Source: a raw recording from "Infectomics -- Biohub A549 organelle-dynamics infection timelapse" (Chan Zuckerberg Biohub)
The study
Live A549 human lung adenocarcinoma cells carrying a fluorescent organelle reporter and a viral-infection sensor are filmed on a light-sheet and label-free microscope, with or without flavivirus infection. With this marker the archive has nine uninfected fields (well A2) and nine Zika virus fields (MOI 5, well B2).

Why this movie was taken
It is one uninfected control field (no virus or vehicle), for comparison with infected wells; it was not chosen for any event. Top panel: fluorescence, green = TOMM20 (mitochondria), magenta = mCherry infection sensor. From general knowledge, not the record, such sensors are anchored in the endoplasmic reticulum and move into the nucleus when cut by the viral protease. Bottom panel: label-free phase of the same field, one plane. 55 frames, 30 min apart, 3 to 30 h after the other wells were infected (archive timing); 0.186 µm per pixel. Fluorescence is a projection that may not span the full cell depth, shown with fixed contrast and gamma 0.7; bright parts can saturate. Bleaching, drift and focus are uncorrected. Fields of one well may overlap.

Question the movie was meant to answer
Without virus, how do the mitochondria, the sensor's brightness and location, and the cells' shape and number behave over about 27 h?

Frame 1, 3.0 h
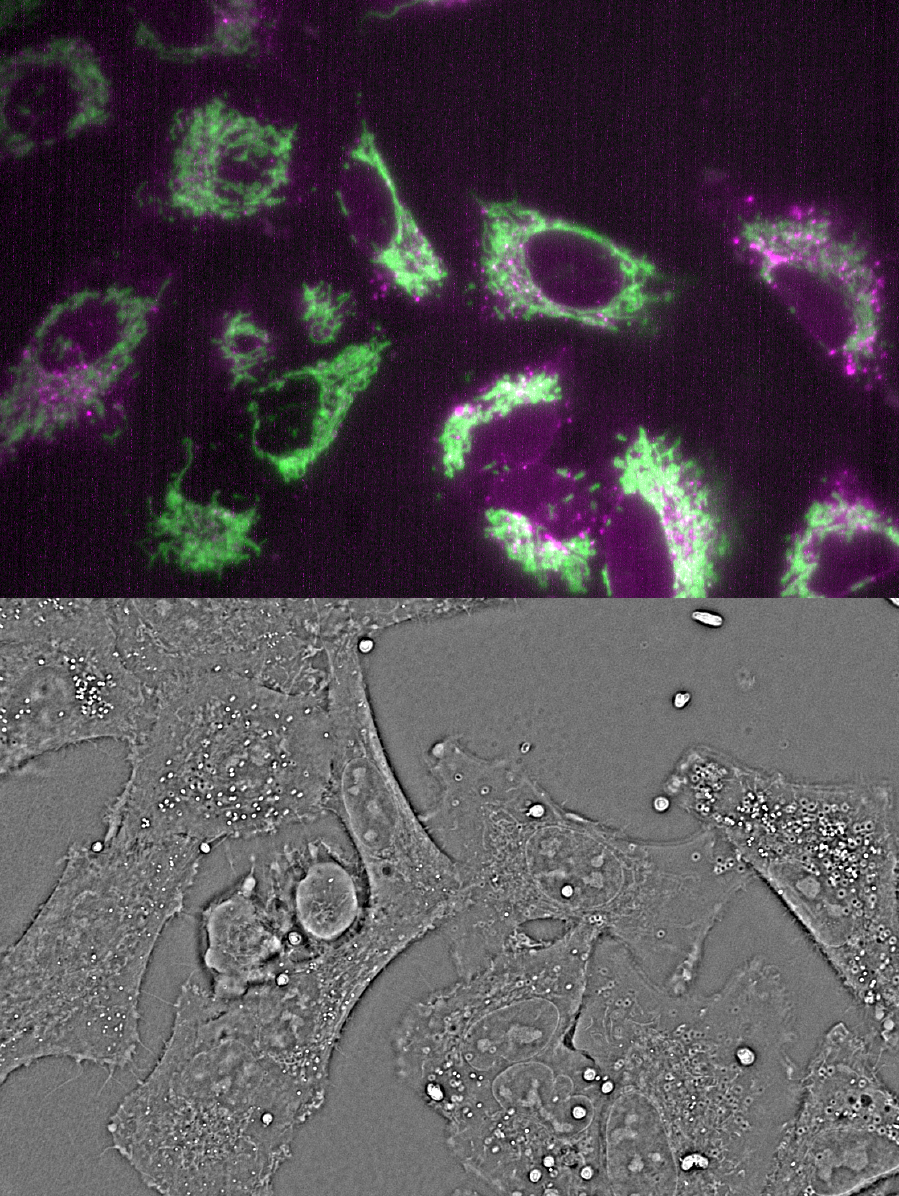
These A549 cells are an adherent lung adenocarcinoma line, and here they are in uninfected, actively growing condition. TOMM20, an import receptor of the mitochondrial outer membrane, outlines networks that normally keep remodelling by fusion, fission and transport along microtubules. The mCherry sensor is probably tethered to the ER until a viral protease frees it to enter the nucleus; with no virus here, the film tests how stable its location and brightness are, alongside mitochondrial form and cell number.

Most cells are well spread, with intact nuclei and nucleoli visible in phase. Their mitochondria crowd around the nucleus, from a filamentous cage in the large central cell to dense crescents on one side of the nucleus in the lower cells, where a few short, separate mitochondria also lie. Two small, rounded neighbours with compact mitochondria are probably daughters of a recent division, though detaching cells could look similar.

The sensor already varies between cells. It is mostly punctate among the mitochondria, perhaps because mCherry resists degradation in lysosomes, but a diffuse signal also fills several nuclei in the lower cells. Nuclear mCherry alone therefore cannot signify infection; a rise over each cell's baseline would be more informative. Refractile granules, probably lipid droplets or lamellar-body-like vesicles, also differ widely between cells.

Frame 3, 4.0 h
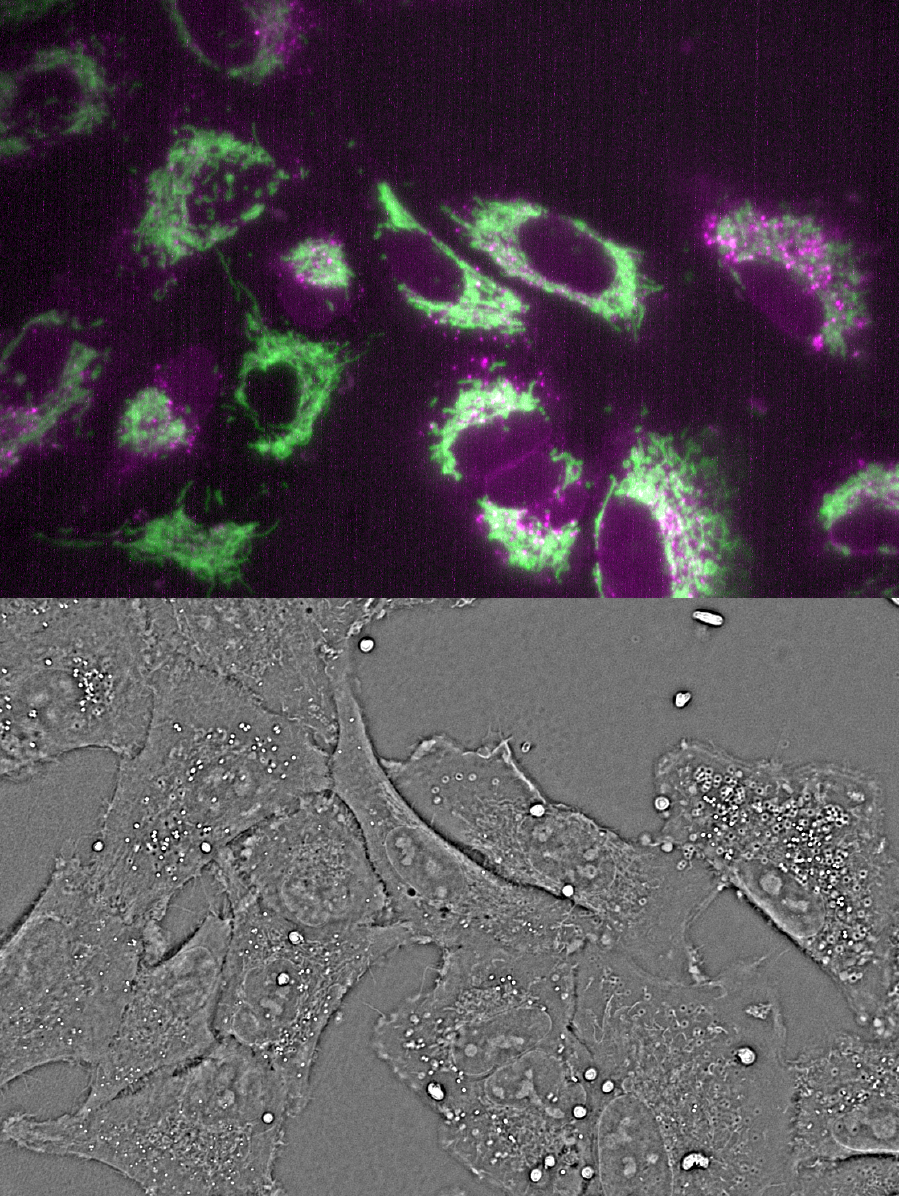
The two small rounded cells have spread and moved apart within an hour, with most of the flattening done by 3.5 h. This strengthens the reading of them as daughters leaving mitosis and argues against detachment: adhesions are probably re-forming as cortical tension falls. Each daughter gathers its mitochondria into a compact cluster beside a now visible nucleus, although their smaller TOMM20 area at 3.0 h may partly reflect tall cells exceeding the imaged depth.

Both daughter nuclei now carry faint, diffuse mCherry without any virus. Nuclear envelope breakdown may have let free or cleaved sensor mix and be captured or imported as the nuclei re-formed.

The spindle-shaped cell has migrated against the large central cell, which has narrowed; both keep filamentous mitochondria. Below them, two nuclei press together, with mCherry brighter along their interface and two separate mitochondrial masses on their outer sides. No clear cell border shows between them, so one binucleate cell is possible, but the divided mitochondria fit two overlapping cells better; the line is probably nuclear overlap or ER between the envelopes.

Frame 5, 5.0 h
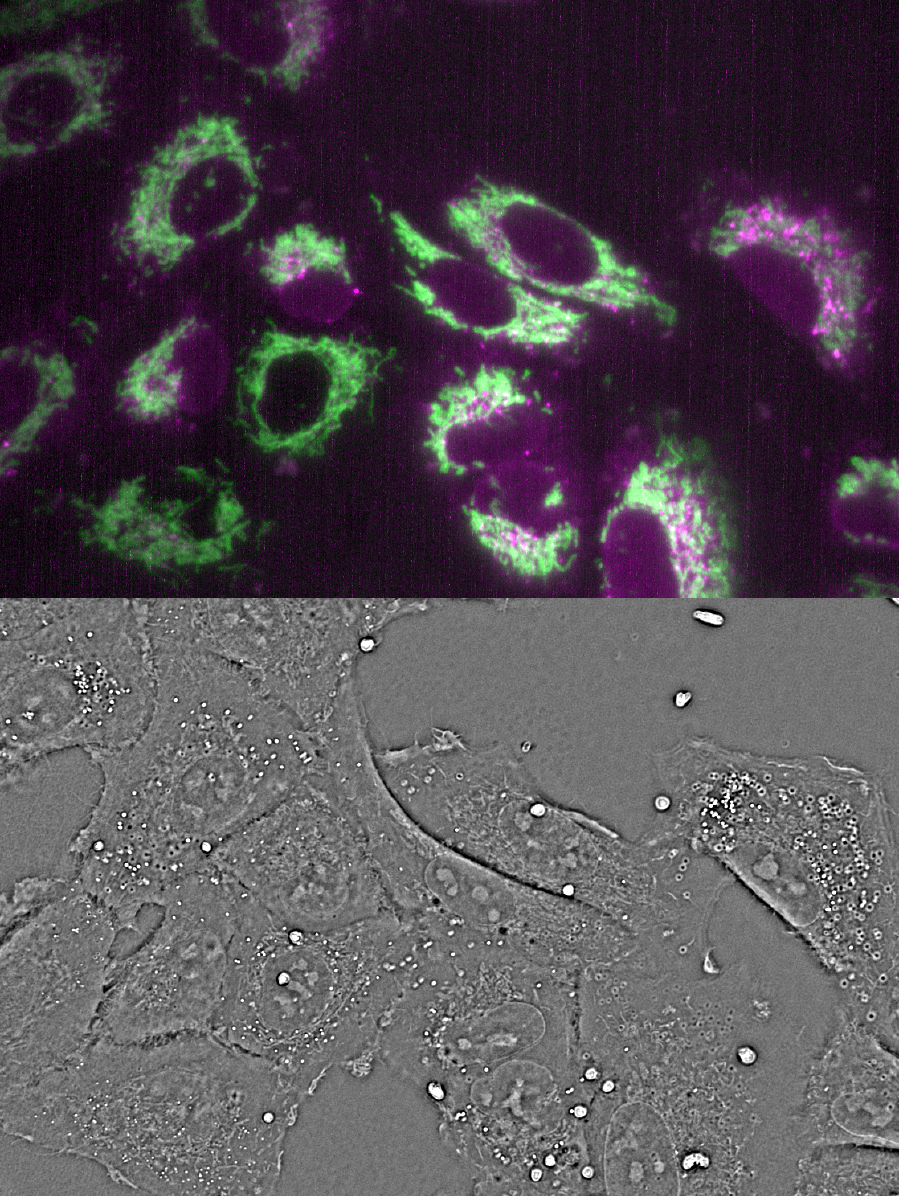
The cells keep spreading and migrating, and their mitochondria follow. The cell whose nucleus almost lacks mCherry loses its long mitochondrial strand by 4.5 h and has an even, filamentous ring around its nucleus by 5.0 h. The cell below it has retracted its thin tail and broadened, opening its mitochondria into an arc. Microtubule-based transport probably redistributes the network as polarity relaxes. The gap beside these cells narrows as their margins advance.

The spindle-shaped cell's nucleus slides along its neighbour, away from the tapered tail, leaving a few mitochondria behind; actomyosin may be pulling the nucleus forward.

Both daughters have opened their mitochondrial clusters into caps beside the nucleus, consistent with continued recovery after mitosis. Their nuclear mCherry persists, so it is a stable baseline so far.

Between the paired nuclei, the bright interface fades as the two nuclear outlines become more distinct, with still no clear cell border. This favours overlap or close contact as its source, though a focus shift could contribute.

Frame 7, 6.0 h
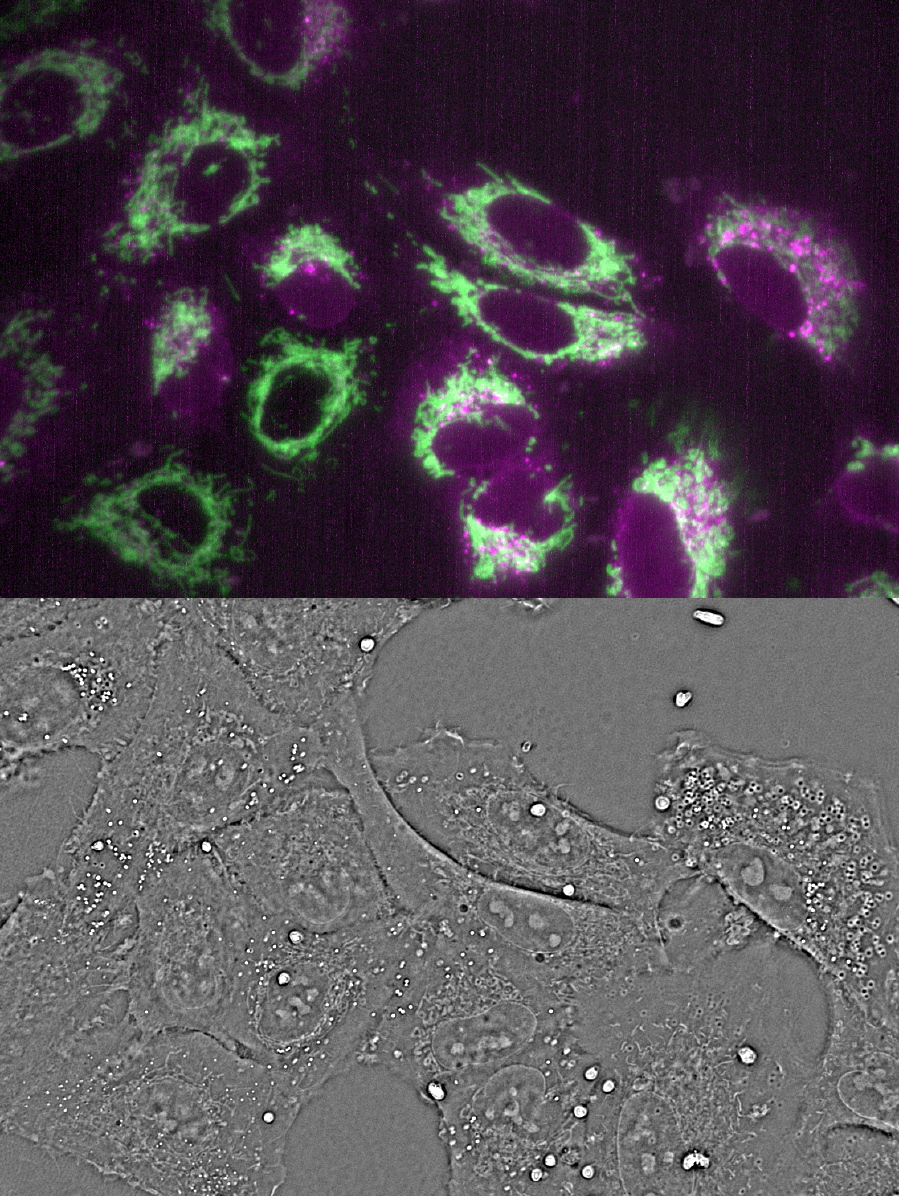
The spindle-shaped cell is still moving its whole body along its neighbour: its nucleus, mitochondria and dense forward cluster advance together, leaving a mitochondrial strand in the tail. This fits sustained polarity, probably with actomyosin carrying the nucleus. Ahead of it, a ruffled protrusion appears in the gap at 5.5 h, and by 6.0 h thin lamella bridges toward the granule-rich cell; which cell owns it is unclear.

In that granule-rich cell, the refractile vesicles disperse from a dense cluster across the cytoplasm, most of it by 5.5 h. Outward microtubule transport is likely, although cell spreading could also thin the cluster. Its mCherry stays punctate in the perinuclear region.

The lowest-left cell has closed its mitochondrial arc into a ring, and the two mitochondrial masses beside the paired nuclei curl further around their outer sides. These networks are repositioning without evident fragmentation. Both daughters keep one-sided mitochondrial caps and diffuse nuclear mCherry, extending the uninfected baseline. No cell divides or dies.

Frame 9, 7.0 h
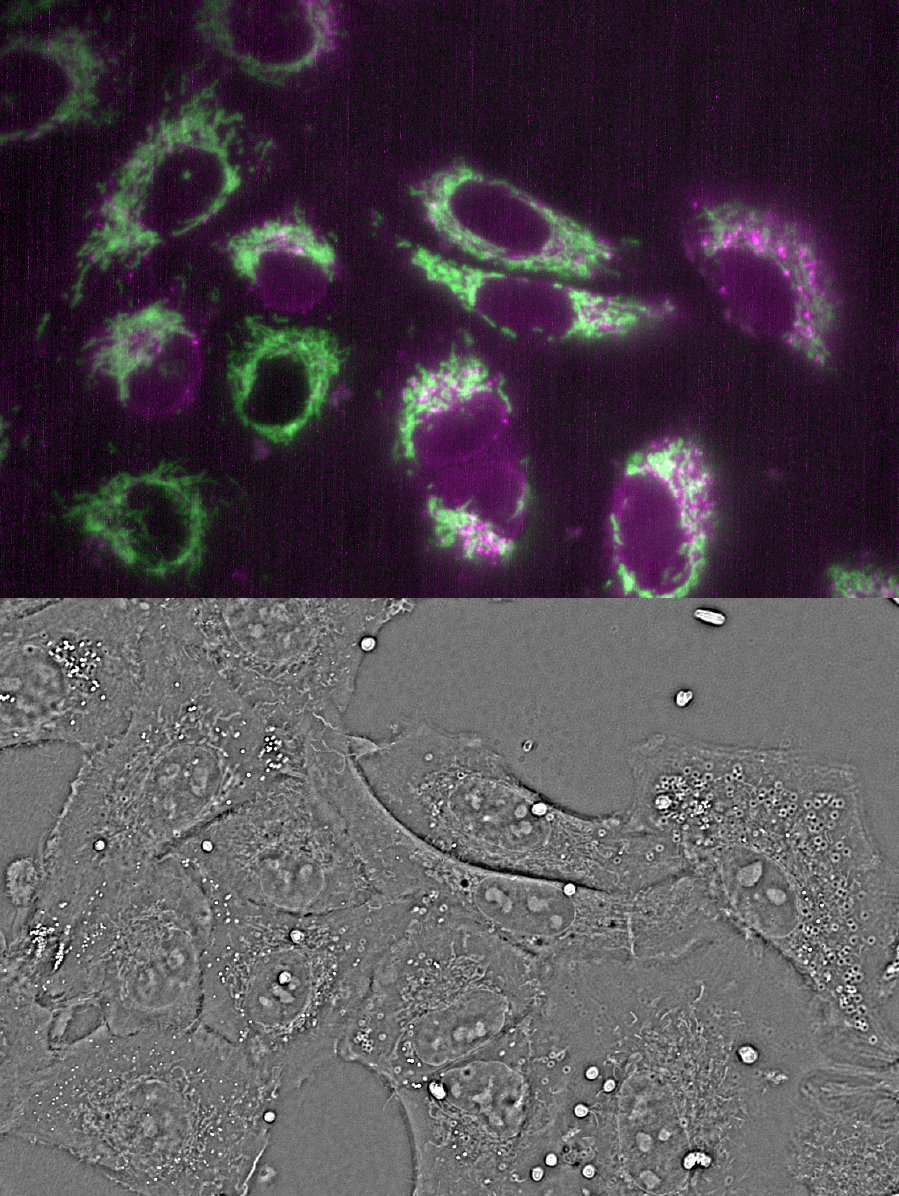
The cells migrate and reposition their organelles without dividing or dying. The scene as a whole slides by about 4 µm over this hour, and fields in both wells slide the same way, so this is stage drift rather than collective migration; only movements between cells are informative. A cell at the opposite margin leaves the field against that drift, so fewer visible cells here means an exit.

The spindle-shaped cell's nucleus keeps advancing, by roughly 7–8 µm relative to its large neighbour, partly because the neighbour slips the other way. By 6.5 h its mitochondria have divided into clusters fore and aft, leaving a thin beaded row alongside the nucleus, probably because a slender body leaves little room there.

One daughter spreads its compact mitochondria into a broader, filamentous cap, mostly after 6.5 h, while the cell near the lower edge wraps more mitochondria around its nucleus. The granule-rich cell's vesicles keep dispersing.

The paired nuclei press together again, with mitochondria at opposite ends and sensor lines between them, as expected of two overlapping cells. The spindle-shaped cell's diffuse nuclear mCherry is now about 1.7 times its 3.0 h level above background, without mitosis, while the granule-rich nucleus changes little. Slow accumulation of free sensor is possible, though flattening and focus could contribute.

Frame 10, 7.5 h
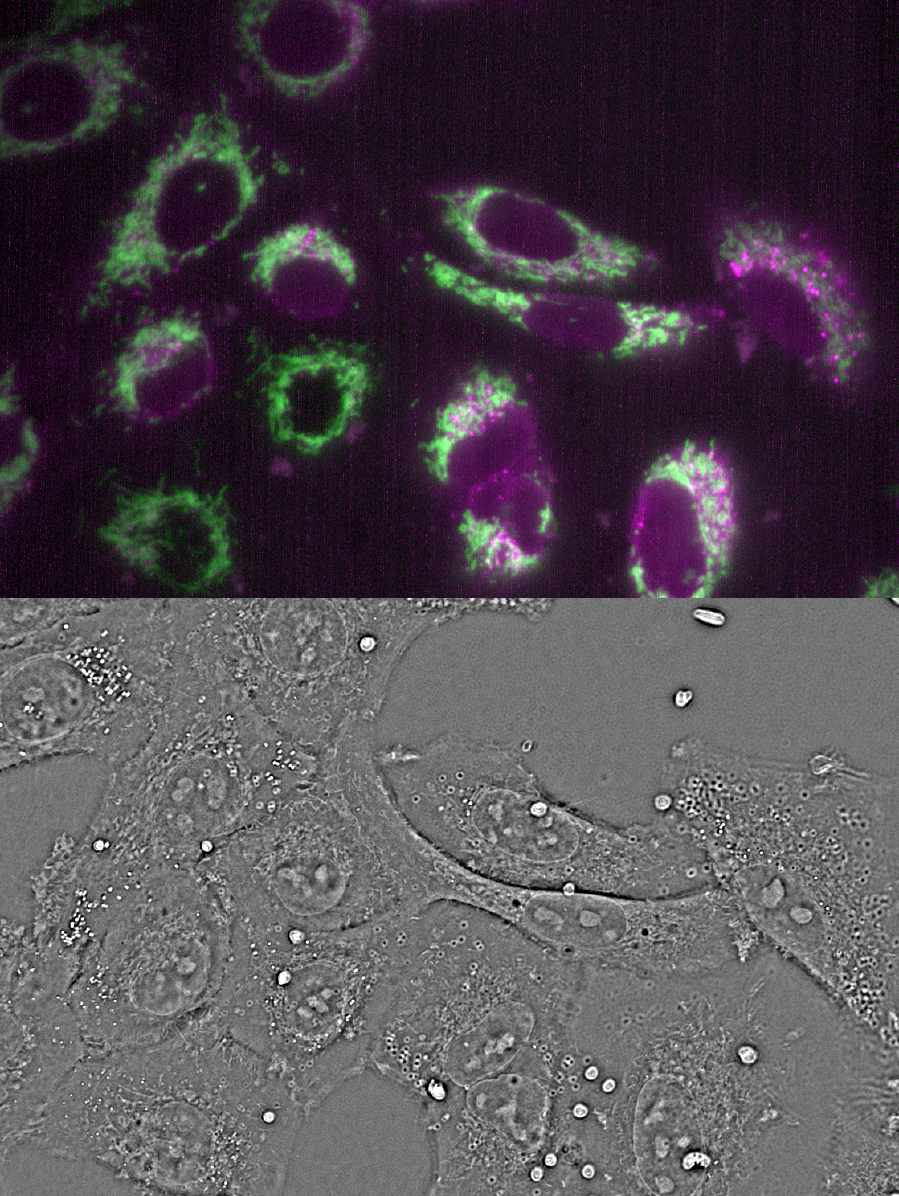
The spindle-shaped cell carries its nucleus forward without pausing. Its nucleus gains roughly 4 µm on the large neighbour's in half an hour, much the same pace as in the hour before. The forward mitochondria keep pace, while the rear cluster lags and stretches into a strand as the cell body behind the nucleus narrows. Actomyosin is probably advancing the nucleus through a body still anchored at the rear.

Nearly all cells also shift together by about 5 µm, bringing another cell's mitochondria in at the left margin. Fields in both wells make the same jump at the same time, and the refractile particles that stay put recur at the same positions in those fields, so the particles lie in the optics and the jump is stage movement, not collective migration.

In the paired nuclei, a curved, punctate sensor line now crosses the contact zone while phase shows two distinct outlines, consistent with ER or envelope membrane there. The cell with little nuclear mCherry stays dark in its nucleus, and its mitochondrial ring becomes more irregular without clear fragmentation. No cell divides or dies.

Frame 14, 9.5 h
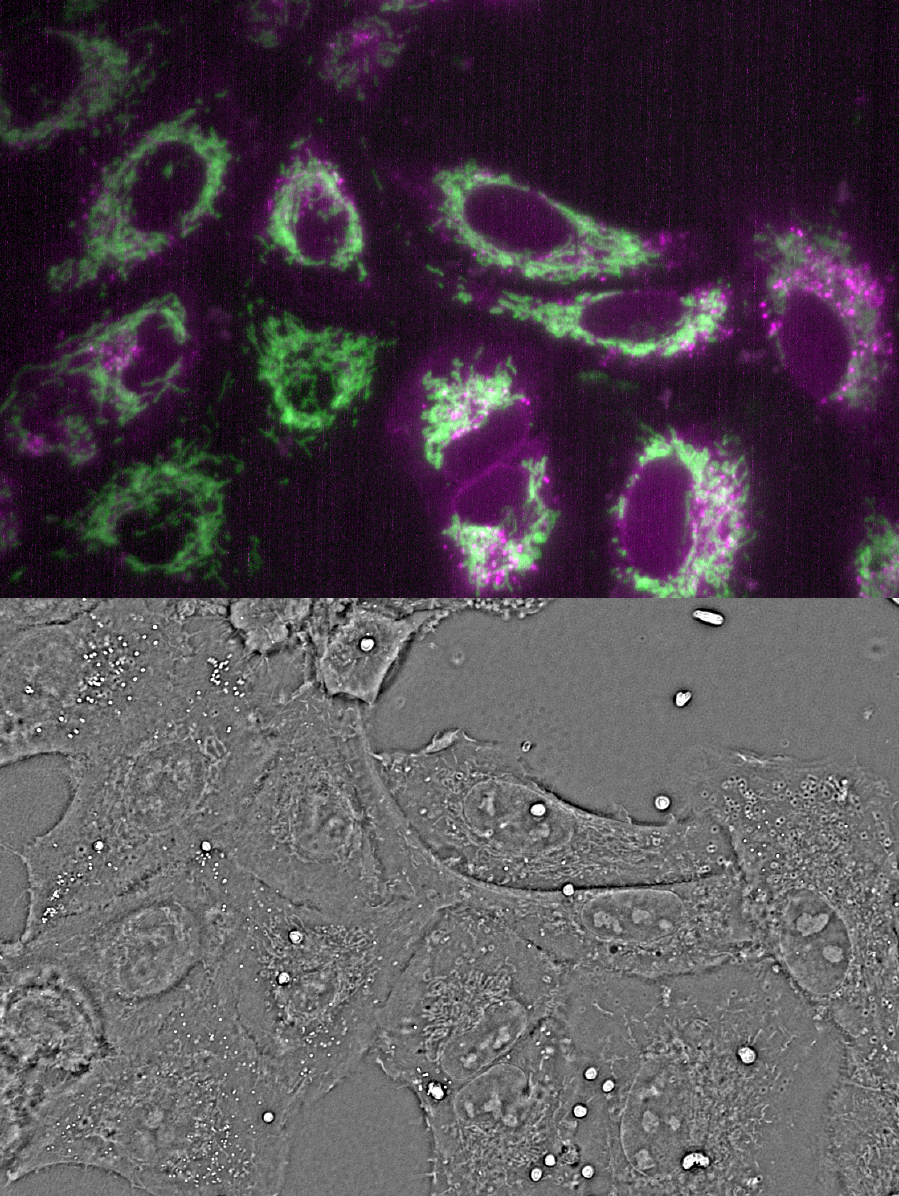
A resident cell at the upper margin divides. It is flat, with a clear nucleus ringed by mitochondria, until 8.5 h; by 9.0 h it has pulled in its edge, leaving radiating retraction fibres and short, dispersed mitochondria, and by 9.5 h two thick-edged daughters lie there, one with a bright sensor clump. At the left margin another flat cell is round by 9.5 h, with patchy mitochondria, and is probably also mitotic, though the field edge cuts it off.

The spindle-shaped cell keeps moving, and its divided mitochondrial network rejoins around the nucleus. Up to 8.5 h the fore and aft clusters stay mostly apart; by 9.0 h filaments line one side of the nucleus, and by 9.5 h they nearly encircle it. The rear strand shortens into a few scattered mitochondria as the body broadens beside the nucleus. This supports the earlier idea that limited space kept mitochondria out, with microtubule transport probably filling the new room.

Both daughters from the first hour extend their one-sided caps into elongated filaments around the nucleus, the upper one almost closing a ring after 9.0 h. The cell with a dark nucleus turns angular and spreads mitochondria across its nucleus, still with little nuclear mCherry. The sensor line between the paired nuclei persists, favouring stable membrane contact over a focus effect.

